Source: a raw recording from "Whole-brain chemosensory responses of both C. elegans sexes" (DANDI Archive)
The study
Adult C. elegans hermaphrodites and males (NeuroPAL strain with GCaMP6s in all neuronal nuclei) were held in a microfluidic chip while food, pheromone, odour, salt, osmotic and toxic cues were flowed past the nose in random order, each for 15 s followed by 45 s of buffer. The collection was made to compare chemosensory responses across the brain between the sexes.

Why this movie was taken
It is the flow-switch control, with plain buffer delivered in place of a cue, in one adult male (20220701_m5), first presentation in that recording. The worm is folded in a U-shaped trap. Left panel: whole field, head on the left (nose up), tail on the right, mid-body out of view; green is GCaMP6s in neuronal nuclei (brighter means more calcium), magenta a calcium-insensitive red marker of neuronal nuclei. Small specks along the body can be gut autofluorescence. Right panel: same head enlarged 2x, GCaMP6s alone in gray. The clip runs 0 to 59.77 s (160 frames, about 0.38 s apart); the control pulse is 15.4 to 30.1 s, with buffer before and after. Each frame is a maximum projection of 23 smoothed spinning-disk planes, so depth is lost and nuclei can overlap. Left-panel pixels are 0.4 µm. Contrast is fixed; motion and bleaching are uncorrected. The clip was not chosen for its content.

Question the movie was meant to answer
Does calcium in head or tail neurons change when the flow is switched without any chemical cue, and if so, where and when?

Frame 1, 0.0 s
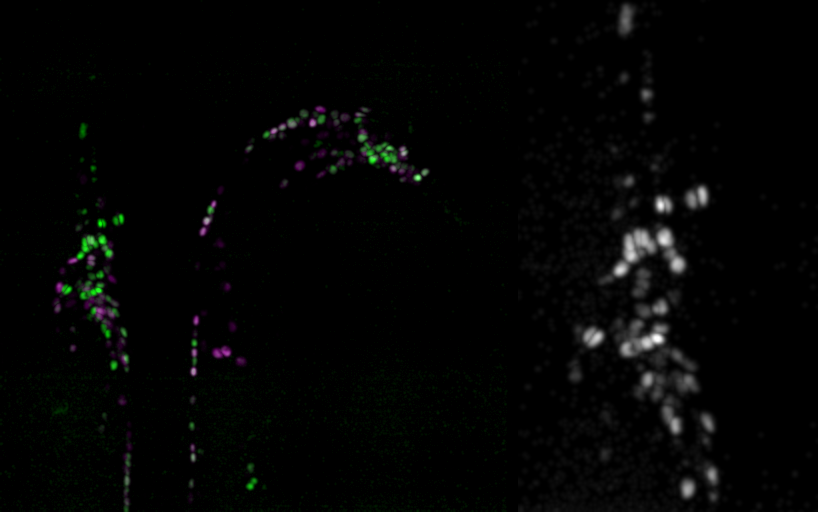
This adult male's nervous system is at rest only in the sense that no cue is present: plain buffer is bathing the nose, and the switch is 15 s away. In the head, ciliated sensory neurons send dendrites to the nose tip and axons into the nerve ring, where interneurons combine their signals and drive motor neurons. The dense head cluster holds the ganglia around that ring, with sparser nuclei toward the nose. Motor neuron nuclei string along the body as the ventral cord, and the crowded tail reflects the male's enlarged ganglia, where most of his roughly 90 sex-specific neurons lie, including those for mating.

When a neuron depolarises, calcium enters and reaches the nucleus with some delay, so nuclear GCaMP6s gives a smoothed record of activity. The control asks whether the switch itself, through pressure, shear or temperature, excites neurons, against a background of spontaneous activity.

Several anterior and mid-head nuclei and a compact tail group are bright in the channel labelled GCaMP6s, while many others are seen mainly in the marker channel. One frame cannot separate high calcium from high expression. The labels also need care: in sister recordings nuclei brighten in the marker channel during odour, salt and food pulses, often where the GCaMP6s channel stays flat. The two are probably exchanged or mixed, so I read calcium from both.

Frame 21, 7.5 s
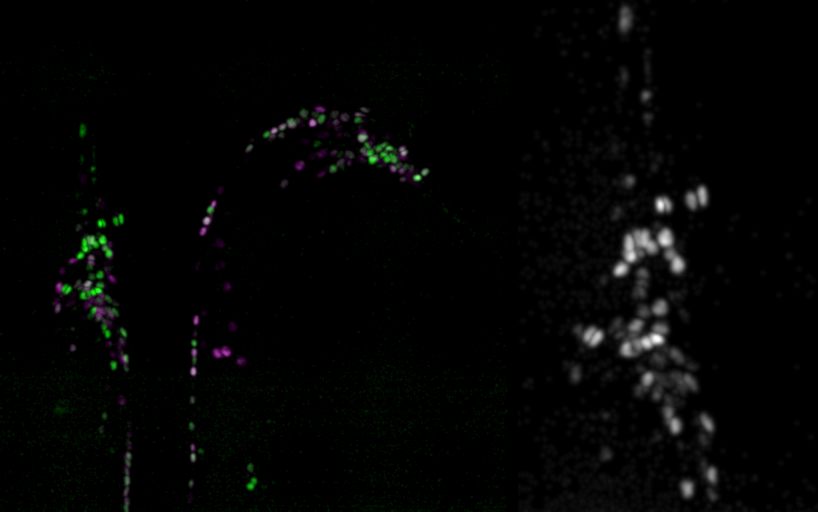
Still in plain buffer, most of this male's head neurons hold steady calcium, but a few are already changing on their own. A mid-head nucleus beside the bright row climbs steadily: its GCaMP6s signal is up by more than half by 7.5 s, and its marker signal is up about fourfold. The elongated nucleus or short process at the lateral end of the anterior arc does the opposite, losing about 40 to 50% in both channels over the same time, while its bright neighbour barely changes.

In the tail, one neuron at the anterior edge of the bright group jumps at about 7 s, roughly doubling its marker signal with a smaller GCaMP6s rise. Its neighbours hold.

The head moves by less than 0.1 µm in these seconds and the changes run in opposite directions in separate cells, so depolarisation and recovery explain them better than focus does. They precede the switch by 8 s or more, so they are spontaneous with respect to it. They also show that the tail, with its male mating circuits, is not silent in a worm given no cue.

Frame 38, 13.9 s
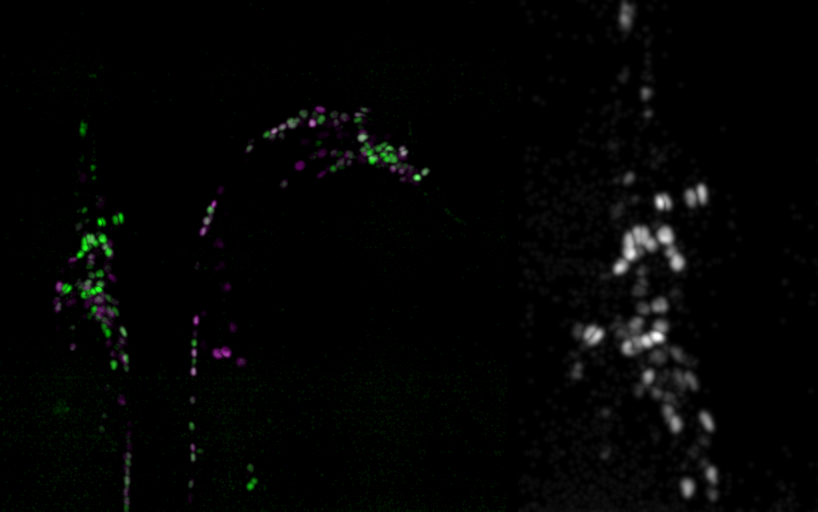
This male's brain begins to change state shortly before the switch. Until about 12 s most neurons hold, although the rising mid-head neuron peaks near 9 s and falls back, and the active tail neuron also peaks near 9 s and eases. A few head and cord nuclei start to lose signal from about 9 to 10 s.

Between about 12.8 and 13.9 s many cells move together. The elongated posterior-head neuron about doubles in the marker channel, and the neuron at the end of the mid-head row does much the same, each with a smaller GCaMP6s rise. Nuclei just behind the arc lose signal, as do some cord motor neurons. Over the same second the head slides about half a micrometre toward the nose, probably because muscle tone changes with the new motor command.

Opposite changes in neighbouring nuclei argue against focus. In other worms, reversal interneurons such as AVA and forward ones such as AVB take turns in this way and drive different cord motor neurons (PMC8570696, PMC5780044), so this is probably such a command switch. Flow is not switched until 15.4 s, so it cannot be the cause.

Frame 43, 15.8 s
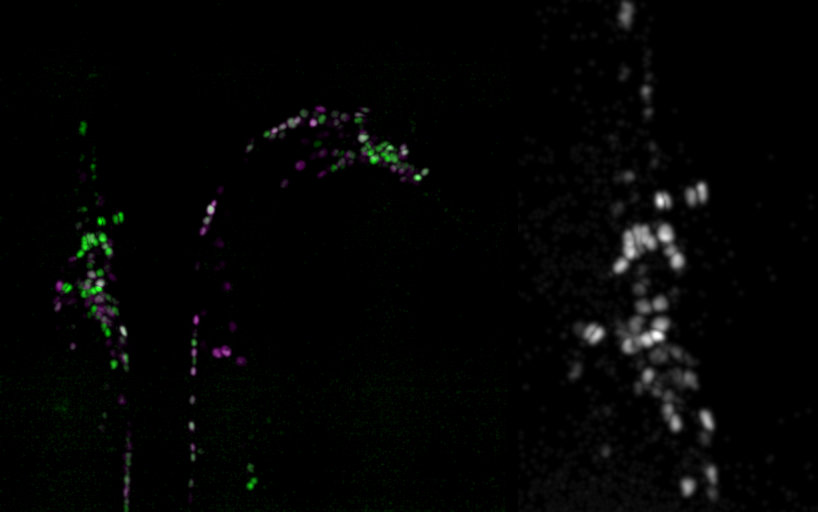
The switch has just begun at 15.4 s, but this male's brain is already far into a change of state that started about 2 s earlier. By 15.8 s the neuron at the end of the mid-head row is about eight times brighter in the marker channel and three times brighter in GCaMP6s than at 12 s. The elongated posterior-head neuron is up about fivefold in the marker and twofold in GCaMP6s. One of the paired nuclei anterior to the row and several cord neurons rise with them. Other head nuclei behind the arc, and neighbouring cord nuclei, fall by about half.

Much of this is in place by 15.0 s, before the valve moves, and in sister recordings the first cue responses come about 1 s after the logged switch. The flow therefore cannot have started it. Opposed changes in neighbouring cord nuclei fit motor neurons of opposite drive exchanging activity.

The head slides about another 0.4 µm toward the nose, again probably through muscle. That movement is far too small, and the changes too selective, for focus to be the explanation. Most nuclei in the tail group show no change at onset.

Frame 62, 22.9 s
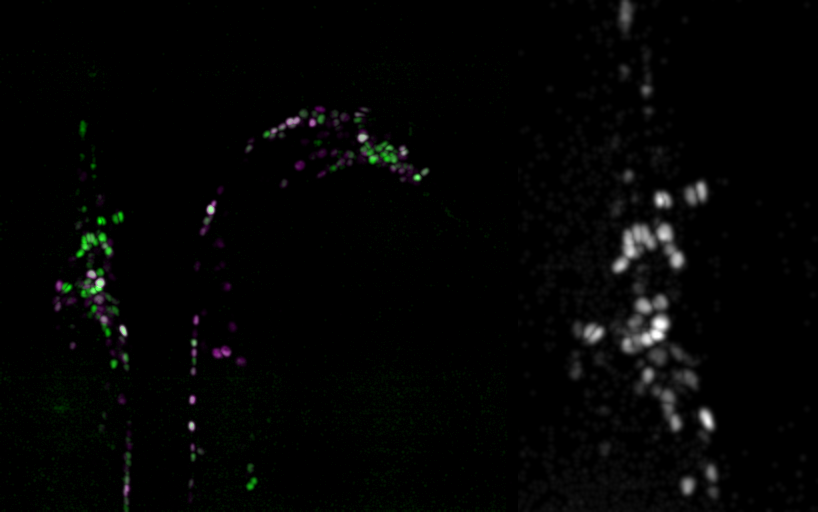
The new brain state completes and settles during the first half of the buffer pulse. The neuron at the end of the mid-head row and the elongated posterior-head neuron reach their plateau by about 18 to 20 s. One of the paired nuclei anterior to the row about triples its GCaMP6s signal over its earlier level, and cord neurons in the same group level off or keep climbing more slowly. The opposing set keeps falling, several of its head nuclei reaching a quarter or less of their level at 10 s. Sustained depolarisation in one set, with inhibition of the other, would produce this ramp and plateau.

Because this switch was under way before the valve moved, I read it as spontaneous. One small posterior-head site behaves differently: a nucleus or close pair holds steady through the state change, then starts to lose signal from about 15.5 to 16 s and is down by more than half at 22.9 s. Its timing suits the arrival of the new stream, though it may only be a late member of the falling set.

Most of the bright arc and tail group hold, but one inner arc nucleus has dimmed and the active tail neuron flares again near 22 s.

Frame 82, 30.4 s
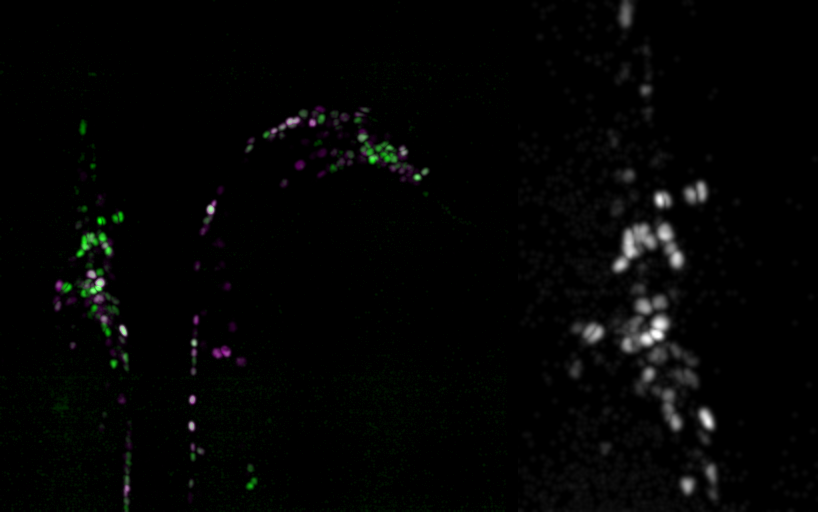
This male's brain holds its new state through the second half of the buffer pulse. The elongated posterior-head neuron and the neuron at the end of the mid-head row stay high, and so does one of the paired nuclei anterior to the row, with only a slight sag. Cord neurons of the same group hold too. The two brightest are near the display's ceiling, so their flatness is partly a limit of the picture, but the cord neurons are below it and still form a plateau. That fits continued depolarisation with calcium entry balancing extrusion.

A few cells join slowly: a mid-head nucleus behind the row, one nucleus of the anterior arc and another cord neuron all keep gaining marker signal. The opposing head and cord neurons stay low or fall further.

The posterior-head site that began to fall near 15.5 s reaches its lowest level at about 30 s, a little over a quarter of its level at onset. In the tail, the active neuron's bout fades after about 25 s in both channels, so calcium is falling there, while most neighbours hold. Flow switched back only 0.3 s ago, too recently to show a response.

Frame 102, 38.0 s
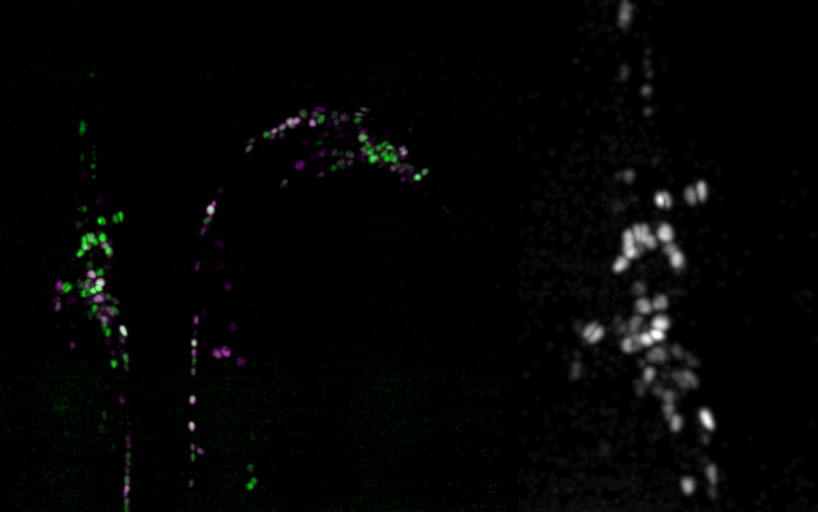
One small posterior-head site recovers soon after the flow switches back, while the brain-wide state carries on. The nucleus or close pair that fell during the pulse begins to brighten at about 31.3 s, roughly 1.2 s after the switch-back, and by 38.0 s its marker signal is up about fourfold, with a weaker GCaMP6s rise. Falling during a pulse and rising when it ends is the pattern of an OFF-type neuron, a class known from stimulus removal in other worms (PMC13661047). Here the pulse was only buffer, so pressure, shear or temperature would have to be the trigger. It is the best candidate for a flow response, but a single pulse cannot separate it from coincidence.

The neurons raised since before the pulse do not switch off. The elongated posterior-head neuron, the neuron at the end of the mid-head row and their cord partners stay high almost 8 s later, with only slight sagging. Opposing head and cord neurons stay low. So the main state was neither started nor ended by the valve.

Most of the anterior arc and tail group hold; the active tail neuron has a small bout near 32 s and then eases.

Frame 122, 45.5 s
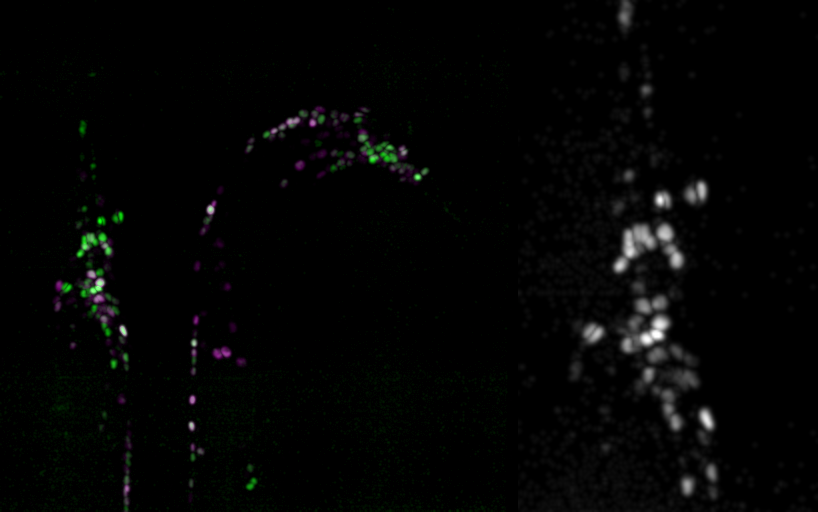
This male's brain state persists 8 to 15 s after the flow switched back, with no new wave of calcium in head or tail. The elongated posterior-head neuron, the neuron at the end of the mid-head row and the cord neurons that rose with them all remain high, sagging by only a few per cent. A partner nearer the tail eases more, losing about a tenth of its signal. The opposing head and cord neurons stay low. A plateau lasting some 30 s is far longer than GCaMP6s decay can explain, so these neurons are probably still depolarised. Mutual inhibition between forward and reversal circuits, known to stabilise motor states (PMC5780044), could hold them there.

The posterior-head site that recovered after the switch-back levels off by about 40 s and stays near the level it had before the pulse. It does not overshoot, as expected if a steady influence was removed and then restored, though chance still has to be excluded.

The bright anterior arc stays steady in GCaMP6s. The active tail neuron has only a small bout near 42 s and otherwise declines, and most tail nuclei are unchanged.

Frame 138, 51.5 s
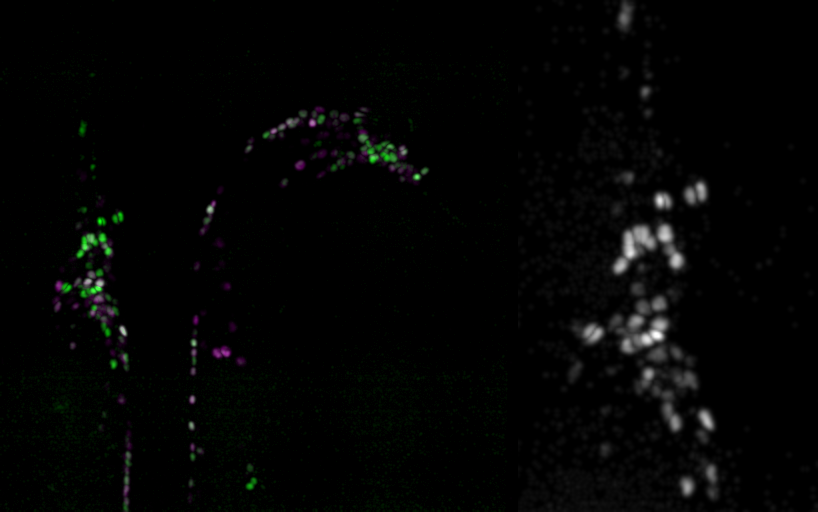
This male's brain switches state again, about 17 s after the flow switched back. From about 47 s the raised group lets go together. By 51.5 s the elongated posterior-head neuron and the neuron at the end of the mid-head row have lost roughly 30 to 40% of their GCaMP6s signal, the paired nucleus anterior to the row nearly half, and cord partners fall too. With depolarisation ending, extrusion outpaces calcium entry.

Other neurons rise as these fall. The mid-head nucleus beside the row that was active near 9 s jumps between about 47 and 50 s, nearly doubling in GCaMP6s and roughly tripling in the marker channel. A nucleus farther back rises over fivefold in the marker channel. The marker changes go in opposite directions in neighbouring cells, so focus or bleaching cannot account for them. This is the reverse of part of the earlier transition, and probably the end of one motor command state.

The head slips back by less than 0.2 µm, and a few tail nuclei flash briefly near 47 to 49 s, perhaps receiving the same command. Neither valve movement is near this moment, so it is spontaneous with respect to flow.

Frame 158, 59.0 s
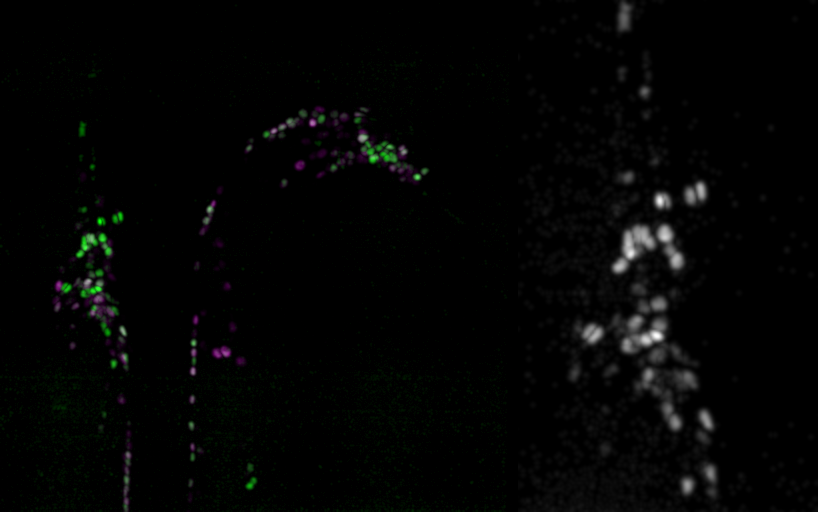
This male's brain goes on relaxing from the raised state, with the two sets of neurons still moving in opposite directions. The elongated posterior-head neuron and the neuron at the end of the mid-head row keep falling but remain somewhat above their level before 12 s, while the paired nucleus anterior to the row is nearly back. Cord neurons that were suppressed now recover, one of them doubling its marker signal between 51.5 and 59.0 s. Exchange of drive between forward and reversal motor neurons would look like this. The return is incomplete: several nuclei behind the arc that fell at 13 s stay low, and the mid-head neuron that jumped at 48 s stays high.

In the tail, the neuron at the anterior edge of the bright group has another bout, rising from about 53.5 s, peaking near 56 s and partly subsiding by 59.0 s. Both channels rise together, it did the same near 7 and 22 s, and the tail hardly moves, so this is probably recurrent calcium activity in one cell.

Neither valve movement is close to these changes. The state outlasted the pulse by 17 s before it broke, which is hard to square with flow holding it.

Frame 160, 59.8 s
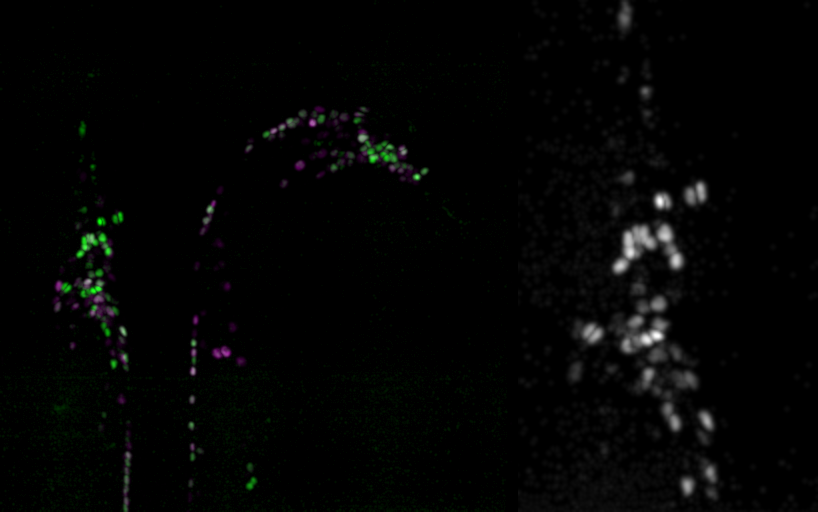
This male's nervous system does not visibly change over the last 0.8 s. The anterior arc, the mid-head row, the elongated posterior-head neuron and the tail group all keep their GCaMP6s levels, and the faintest head nuclei only flicker near background. So short an interval cannot show whether the slow posterior-head decline has stopped, because nuclear calcium and GCaMP6s change over seconds.

The clip ends almost 30 s after the switch-back with the brain only part of the way back to its first state. The elongated posterior-head neuron is still above its starting level, some head nuclei behind the arc remain suppressed, and most of the tail group is little changed. For this one control, that argues against a strong, widespread response to flow switching. The large change began before the valve moved and ended long after it moved back. The open question is the small posterior-head site that fell after onset and recovered after the switch-back. If flow drove it, it should dip at the same delay in repeated buffer pulses; spontaneous activity should not keep that timing.

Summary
In this male, ciliated sensory neurons sample fluid at the nose, nerve-ring interneurons combine their signals, and cord motor neurons act on them. The main event is a brain-wide change of state. From 0 to about 12 s most neurons were steady, with spontaneous activity in a mid-head neuron and one tail neuron. From about 13 s, some 2 s before the pulse (15.4 to 30.1 s), about twenty nuclei in the head, cord and body rose and a similar number fell. The neuron at the end of the mid-head row, the elongated posterior-head neuron and several cord neurons plateaued by about 20 s and held until about 47 s, when they fell and some others rose. The return was incomplete at 59.8 s. The head slid about 0.9 µm toward the nose with the first change, probably through muscle. These changes are largest in the channel labelled as the calcium-insensitive marker. Neighbours change in opposite directions, and in sister recordings nuclei in that channel follow odour, salt and food pulses, so it must carry calcium signal; the labels are probably exchanged or mixed.

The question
Calcium changed in many neurons, but mostly not because of the flow. The large transition began before the valve moved and before fluid could arrive, about 1 s later, and it ended about 17 s after the switch-back. One small posterior-head site is the exception: it fell from about 15.5 to 16 s, stayed low through the pulse and recovered from about 31.3 s. That is an OFF-type pattern and the only clear change tied to both edges. One pulse cannot prove it, because its fall overlaps the state change. In the tail no clear change was locked to the switch; one neuron had repeated bouts, near 7, 22 and 54 s, at other times. Weak or depth-hidden responses cannot be excluded.

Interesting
1. Cord neurons rise and fall in opposite groups together with head neurons. This probably reflects the reversal and forward circuits, in which AVA drives A-type and AVB drives B-type motor neurons with mutual inhibition (PMC5780044). Confidence is high that the groups oppose, moderate on the circuit, and low on which state is which. NeuroPAL identities would name the cells, and silencing AVA should abolish the plateau in its motor partners.

2. The posterior-head site may sense flow, pressure or temperature. Confidence is low to moderate. Repeated buffer pulses at random times should give the same dip and delay, and blocking mechanosensory or thermosensory transduction should remove it.

3. One tail neuron at the anterior edge of the bright group has bouts lasting several seconds, out of step with the head state. Confidence is high that it is active, low on its role. It could belong to a male mating circuit running on its own. Identifying it and comparing hermaphrodites would test that.

